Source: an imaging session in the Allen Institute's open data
# Visual cortex turns down while a running mouse stops to drink

A mouse runs on a disc and watches one photograph flash again and again. When the photograph changes, it brakes, licks and receives water. In the upper layers of its primary visual cortex, about four of 200 excitatory neurons are detectably active on an ordinary flash. About ten answer the new picture. On the next flash, three quarters of a second later, about one does.

That looks like very fast adaptation, but three flashes later the response is back above its usual level, although the picture has stayed the same. On the few occasions when the mouse missed the change and kept running, the average response did not collapse. In this animal, the response during drinking was far smaller than the response after forty repetitions of a picture.

The same patch of cortex holds a second surprise. Four cells work in opposition to the rest: pictures silence them and a blank screen releases them. One of them, an unusually bright and possibly abnormal cell, supplies most of what would otherwise be called this circuit's spontaneous activity.

## The circuit and the experiment

Excitatory neurons in layer 2/3 of primary visual cortex receive visual input largely through layer 4 and pass their output to higher visual areas. Local inhibitory cells keep their firing sparse. Among these, somatostatin cells inhibit the excitatory neurons, and VIP cells inhibit the somatostatin cells. Running and arousal act on all of them.

The 200 neurons described here lay 175 micrometres deep in a 113-day-old male mouse from the Allen Institute's Visual Behavior project. They carried the calcium indicator GCaMP6f and were imaged 31 times a second. "Activity" means the summed size of detected calcium events, which favour bursts and miss many single spikes. Where it matters, two other measures are given: the rise in cell-body fluorescence after subtracting the surrounding glow, and the rise in that glow itself, the neuropil, which pools nearby axons and dendrites.

For an hour, one of eight natural pictures flashed for 250 ms every 750 ms. Licking after a change of picture earned water, and licking too early postponed the change. A few flashes, 146 in all, were omitted. Five minutes of grey screen came before and after the task, followed by ten showings of a 30-second film. The mouse had trained on other pictures, and this was its third session with these eight.

It was a keen runner and an impulsive licker. It ran for 88% of the task, at a median 35 cm/s. It caught 155 of 171 changes, with a median reaction time of 0.41 s, but it also licked at 18% of ordinary repeats. Below, the "usual" response is the response to the same picture from its seventh consecutive flash onward.

## Each cell has a picture and a moment

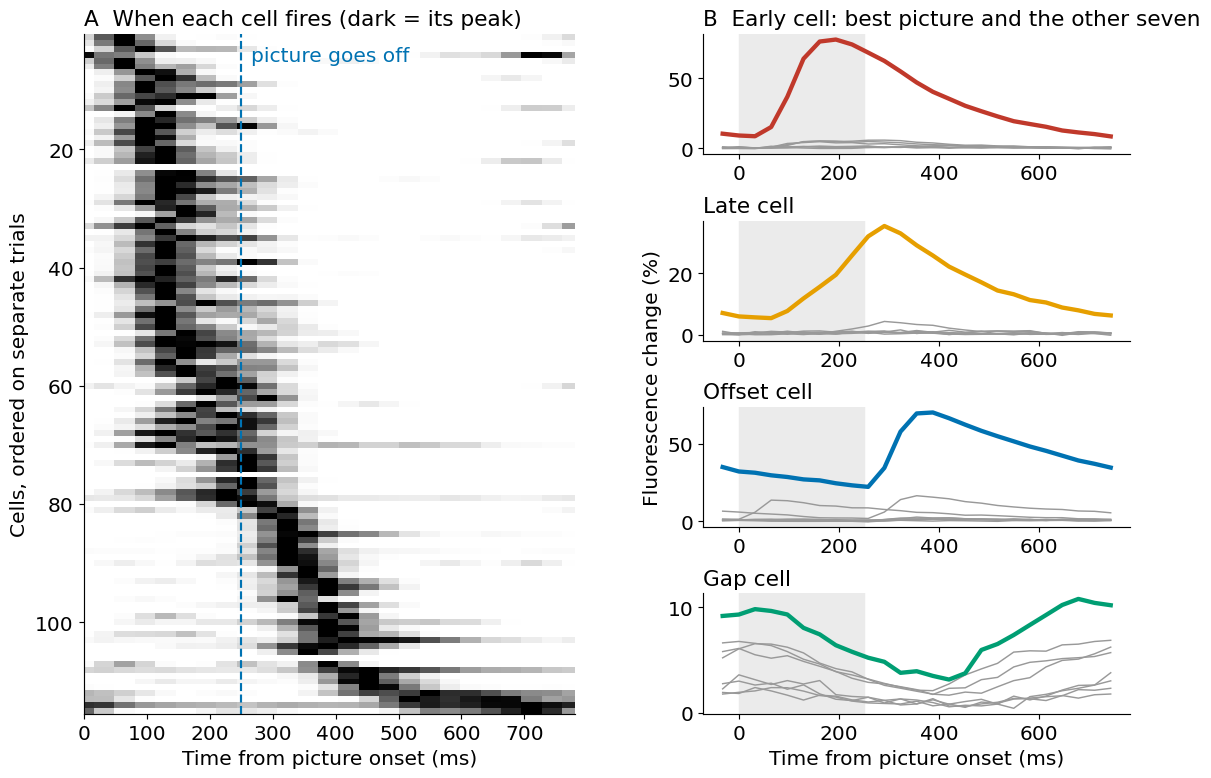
Of the 200 cells, 115 fired at a consistent time in the flash cycle, and together they covered almost all of it (panel A). Sixty early cells peaked 65 to 160 ms after picture onset. Twenty-one late cells peaked at 190 to 290 ms. Thirty offset cells peaked at 320 to 490 ms, after the picture had gone. These 111 are the "picture cells". The remaining four, the "gap cells", peaked at 550 to 710 ms, just before the next flash. The groups are convenient cuts through a fairly continuous sequence.

The order was dependable. In separate halves of the trials, 90% of cells peaked within 32 ms of the same time. Among picture cells that answered more than one picture, 82% stayed on the same side of the divide between onset and offset firing for their best two.

The cells were also narrowly selective (panel B). A cell's best picture drew a median 64% of its activity on held-out trials, where indifference would give 12.5%. Yet the median cell produced a detectable event on only 8% of the flashes of that picture, and just nine cells did so on more than half. Ten cells supplied half of all picture-cell activity.

The population still identified the picture on 96% of held-out repeats when read from its fluorescence, which includes responses too small to count as events. Detected events alone gave 66%. The fluorescence of the 20 most reliable cells reached 87%, and the other 180 together did about as well.

Narrow tuning and offset responses are both known in this task (Garrett et al., 2020, eLife). The likely explanation is that early cells follow the first volley from layer 4, while later cells depend on slower inputs or on the waning of inhibition. Offset cells may treat the disappearance of a bright or dark patch as a stimulus in its own right.

## The response collapses during drinking

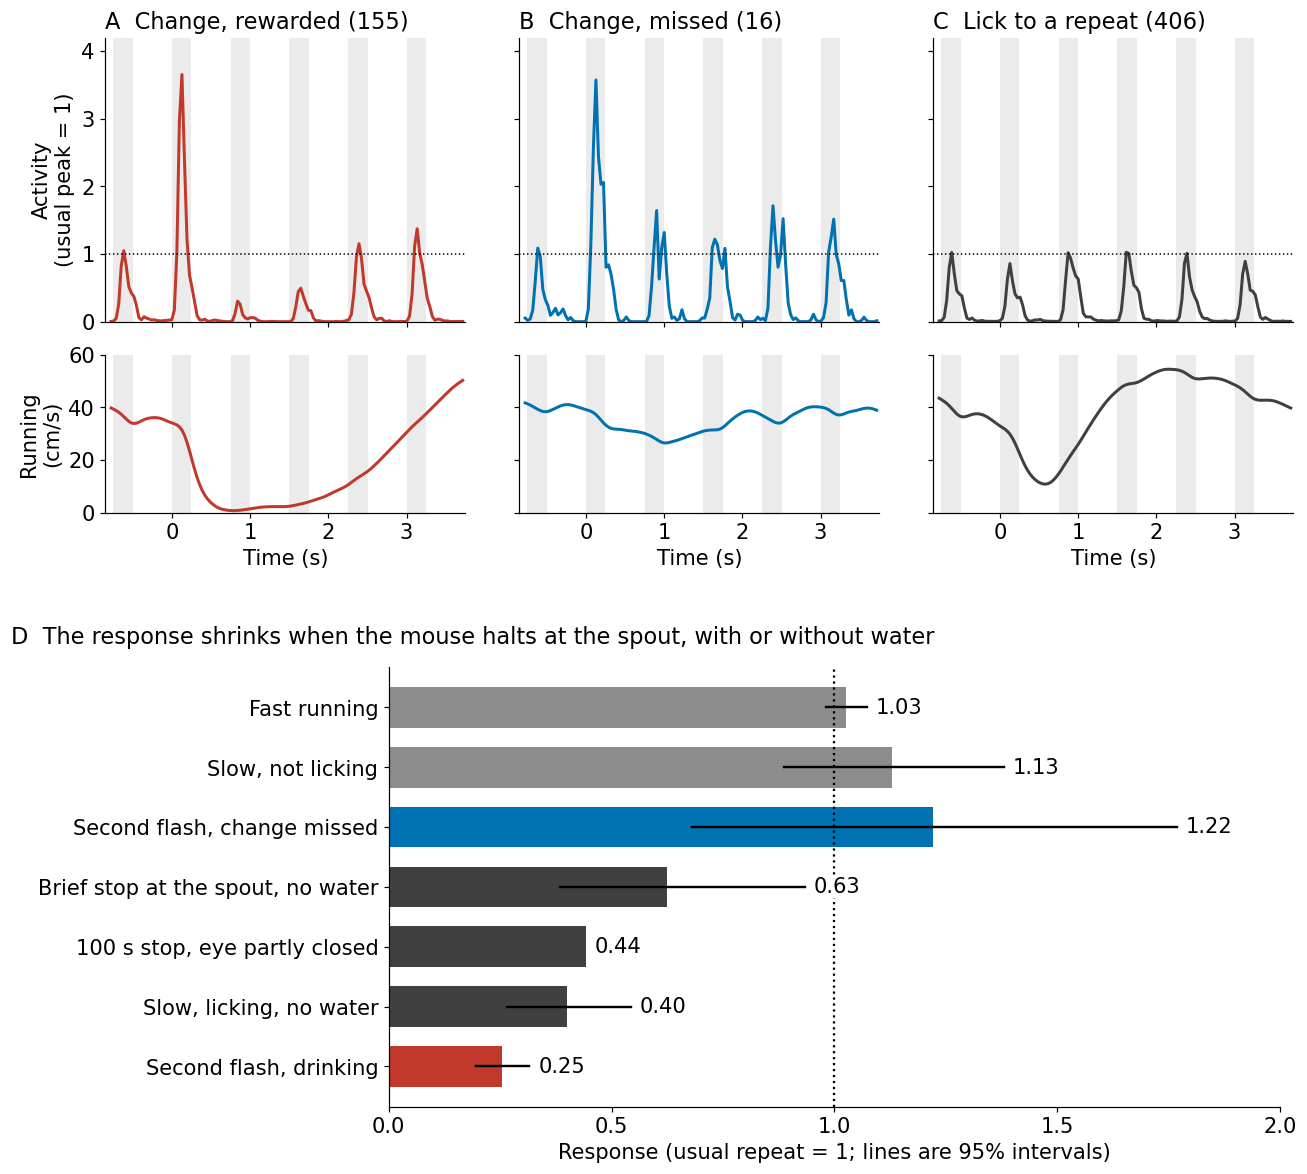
After a detected change, the mouse came to a near halt within about 0.45 s and licked for a little over two seconds. Cells that normally fire during the picture gave only 0.25 of their usual response to its second flash (95% interval 0.19 to 0.32). They gave 0.50 to the third, 1.16 to the fourth and about 1.4 to the fifth and sixth, as the mouse sprinted off again (panel A; grey bands mark flashes).

The dip was widespread, appearing in 75 of the 81 early and late cells and for all eight pictures. Cell-body fluorescence put the second response at 0.35 of usual and the neuropil at about 0.2. The picture was muted but still present. Discounting the glow left by the first flash, the population identified it on about 60% of second flashes, against 99% of first flashes.

Repetition alone does not explain the dip. After the 16 missed changes the second response averaged 1.22 of usual (panel B). That contrast rests mainly on the most often missed picture, where the second response was about 0.1 after 13 catches and 1.7 after eight misses. The other eight misses averaged about 0.5, but in most of them the picture barely drove these cells or the mouse stopped anyway. Fatigue of individual cells is unlikely, since cells with no detected event on the first flash were suppressed too.

The eye stayed open during drinking, gaze barely shifted and the resting fluorescence of undriven cells held steady. The brain moved by about a fifth of a cell width, but the dip was no deeper when it moved more. The pupil narrowed later and was smallest around the third and fourth flashes, when the cells were already recovering.

Water was not required (panel D). After a mistaken lick at a repeat, the mouse was usually speeding up again by the next flash, and the response was 1.12 (panel C). But when it stayed slow, below 15 cm/s, and licked through a flash without reward, the response fell to 0.40. Slow flashes without licking gave 1.13. Faster running mattered little, with responses of 1.00 at 20 to 50 cm/s and 1.03 above that.

Short unrewarded stops gave 0.63, and one 100 s stop near the end of the task gave 0.44. These do not isolate stillness. The mouse touched the spout in every stop, and in the longer ones its eye was partly closed, perhaps from grooming. A showing of the film watched during a similar stop still evoked 84% of the activity of the previous five, which argues against a general shutdown at rest. Licking is not the whole story either. On the fourth flash after a change, with the mouse still licking, the response was 1.5 if it had begun to run and 0.8 if it had not.

Running is known to strengthen visual responses and to recruit several inhibitory cell types (Pakan et al., 2016, eLife). Electrical recordings in this task also find mostly suppression around reward, most prevalent in primary visual cortex (Souza et al., 2026, Frontiers in Behavioral Neuroscience). My guess is that running keeps already adapted inputs just strong enough to fire these cells, and that halting at the spout removes this support. This session cannot cleanly separate stopping from sustained licking.

## The change signal is in the first wave

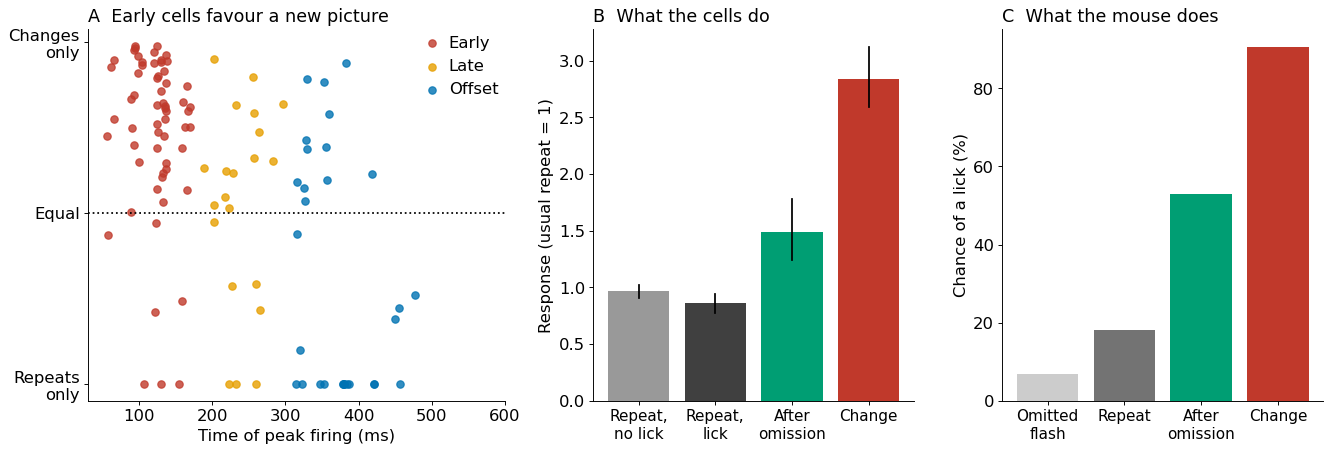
A new picture evoked 2.8 times the usual response in cells that fire during the flash. The factor was 1.8 in cell-body fluorescence and 2.4 in the neuropil. The gain was unevenly shared (panel A). Of the 60 early cells, 53 preferred the first flash to later repeats, and as a group they gave 2.9 times their usual activity. Late cells gave 1.7 times. Offset cells gave only 0.8 times their usual offset response.

The earlier a cell fired, the more it favoured change (rank correlation with peak time −0.41, with timing taken from repeats alone). Offset cells do fire while the mouse is braking, which could mask a gain. However, compared with repeats on which the mouse also braked and licked, a change still raised early cells about 3.4-fold and offset cells only 1.2-fold.

The first wave, peaking near 130 ms, therefore reports both which picture is present and that it is new, almost 300 ms before the typical lick. The offset wave mainly reports which picture it was. A plausible cause is depression at the synapses that drive early cells: a new picture arrives over rested synapses and a repeated one over tired ones. A network model built on this principle reproduces both neural adaptation and mouse errors in this task (Hu et al., 2021, PLoS Computational Biology).

## A longer pause imitates a change, but these cells do not explain the errors

Omitting a flash lengthens the blank from 0.5 to 1.25 s. The picture cells did not fill in the missing image. Their activity dropped to 4% of usual, and the population identified the expected picture on only 18% of omissions, close to guessing.

When the same picture returned, it evoked about 1.5 times the usual response, or 1.4 times in cell-body fluorescence. The mouse often acted as though it had changed. It licked at 53% of these returns, against 7% of the omissions themselves and 22% of ordinary repeats at a similar time since its last lick. Across kinds of flash, cells and behaviour thus rose together (panels B and C of the figure above), as the synaptic depression account predicts.

From trial to trial, the link failed. Repeats that drew a mistaken lick evoked slightly less activity than those that did not, 0.86 against 0.96 of usual. Returns after an omission were no larger when the mouse licked than when it held back. The population correctly identified the new picture on all 16 missed changes. Twelve of those misses involved just two pictures, one of which barely drove these cells, but caught and missed changes to the same picture did not differ reliably.

This patch carries evidence that the mouse could use, but its fluctuations do not appear to trigger the licks. The decision probably pools a much larger population and adds the animal's own urge to lick after a few seconds of waiting.

## A blank screen releases four cells, and one dominates

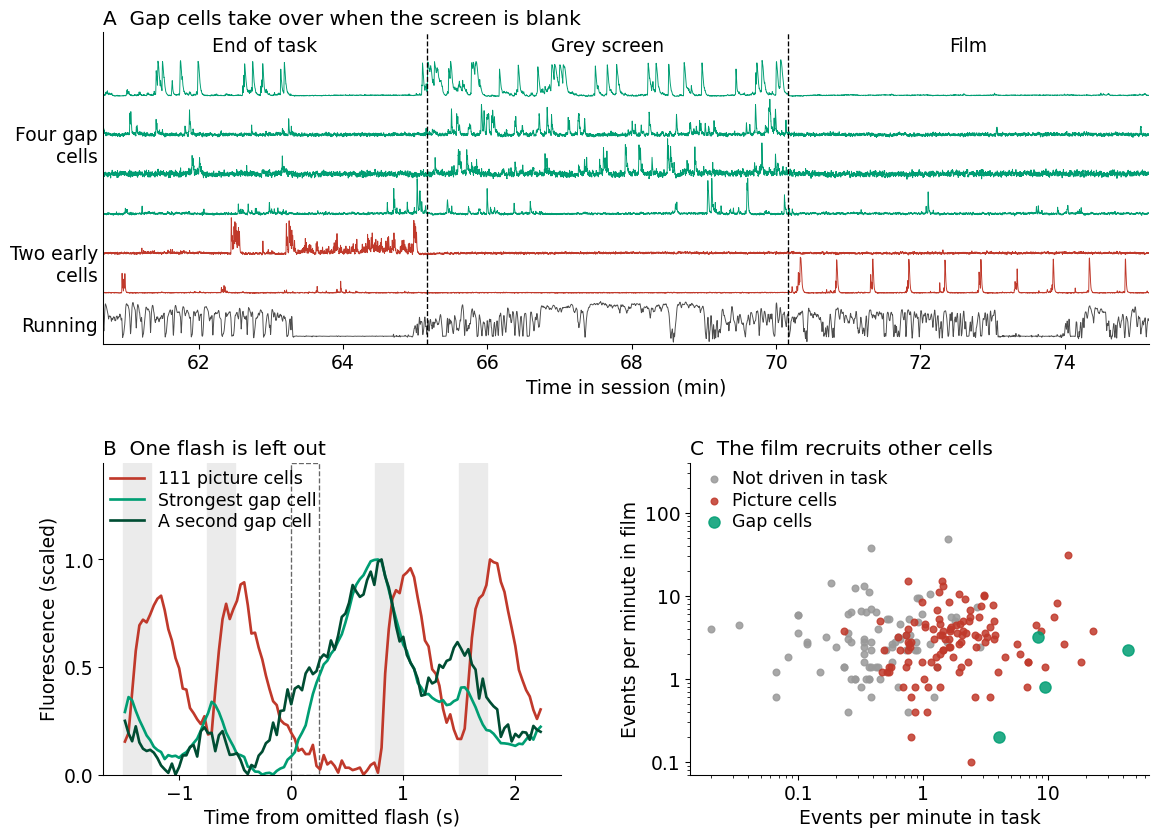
With nothing to look at, most of the circuit was nearly silent, even though the mouse ran for 94% of the time. Picture cells averaged 0.2 events a minute on the grey screen, against 2.8 in the task. In more than nine minutes of grey, 83 of the 200 cells had no detected event.

The four gap cells produced 81% of all grey-screen activity, but one of them alone produced 72%, in huge, long bursts (panel A, top trace). Counting separate bursts regardless of size, the four supplied about a third. In the task, each flash cut their firing and each blank let it build again. The continuous film reduced three of them to 6% or less of their grey-screen activity, and the fourth to 31%. They lay far apart and were only weakly correlated (0.11 at most), so they seem to be separate cells obeying a similar rule.

The same four supplied 89% of the activity during omitted flashes, again mostly through the strongest. Two kept climbing until the next picture arrived (panel B). This resembles a signal of violated expectation, but the strongest cell was just as active on the grey screen after the task, when no flash was due. Release from suppression could therefore explain it, although the cell was only about a quarter as active on the grey screen before the task. The second cell was 3.5 times more active during omissions than on the later grey screen, so it may add a rebound or a timing signal.

Cells suppressed by contrast are a known minority in the visual system, and in this area many are VIP interneurons (Millman et al., 2020, eLife). Ramping between flashes is likewise typical of VIP cells viewing familiar pictures and rare in excitatory cells (Garrett et al., 2020). The gap cells may be excitatory neurons that receive steady drive and are inhibited by almost any picture. The strongest, which also fell almost silent during drinking and the long stop, deserves caution. It was the brightest cell in the field and lacked the usual dark nucleus, so it could be overloaded with indicator or be a stray labelled interneuron.

Spontaneous activity bore little trace of the picture code. During the task, cells that preferred the same picture fluctuated together slightly more than other pairs (correlation 0.018 against 0.007, beyond chance). On the grey screen that difference was not detectable (0.019 against 0.017). With so few events, weak replay could have gone unseen.

## The film wakes the quiet cells

The 85 cells that the task did not measurably drive were far from unresponsive. Their median rate rose from 0.4 events a minute in the task to 2.8 in the film, close to the 3.0 of the picture cells (panel C of the figure above). Thirty-one percent of them followed the film reliably, meaning a correlation above 0.2 between showings. So did 34% of the picture cells.

A cell's total activity in the task said nothing about its total activity in the film (rank correlation 0.01). Apart from the gap cells, the busy minority was therefore largely set by the stimulus. Eight still pictures probably miss the features that most of these neurons need, while a film offers motion and many more patterns. The film also came last, when the pupil was widest, so arousal may have helped. Its first showing evoked 1.8 times the activity of the later ones, perhaps another sign of the circuit's preference for fresh input.

## Over the hour, the code holds while its members shift

Responses also declined slowly. Within a run of one picture, the response slid from 1.28 of usual on flashes five to eight, which include the sprint after drinking, to 1.03 on flashes 13 to 20 and 0.83 beyond the fortieth. This may be slow adaptation, although later flashes also came longer after the last reward.

The decline did not accumulate across the hour. The summed response to repeats in the last third of the task was within 10% of that in the first third. The gain at a change was 3.1, 2.7 and 2.8 in successive thirds. Of 32 reliably firing picture cells, 31 kept the same best picture, and a readout trained on the first third still identified 91% of repeats in the last.

Beneath this steady total, about a third of the picture cells grew significantly stronger or weaker, in similar numbers. These trends were only weakly related to changes in the cells' resting brightness, which argues against a simple loss of focus. However, the imaged field slid sideways by more than a cell width, and only about half of the trends survived allowing for a drift in gaze. They should not be taken as proof of learning.

The drinking dip itself deepened. The second response fell from 0.39 of usual in the first third to 0.22 in the second and 0.16 in the last, and the other two measures fell as well. The mouse also stopped more completely, its speed on that flash falling from about 2 cm/s to zero, which may explain some of the change. Meanwhile the hit rate stayed near 90% and the pupil widened by 12%, so rising arousal may also have sharpened the contrast between running and drinking.

All of this comes from one field in one unusually active mouse, and none of the proposed mechanisms was tested directly. In this animal, the size of a layer 2/3 response reflected three things together: whether the picture suited the cell, how recently it had been seen, and whether the mouse was running or had stopped at the spout.

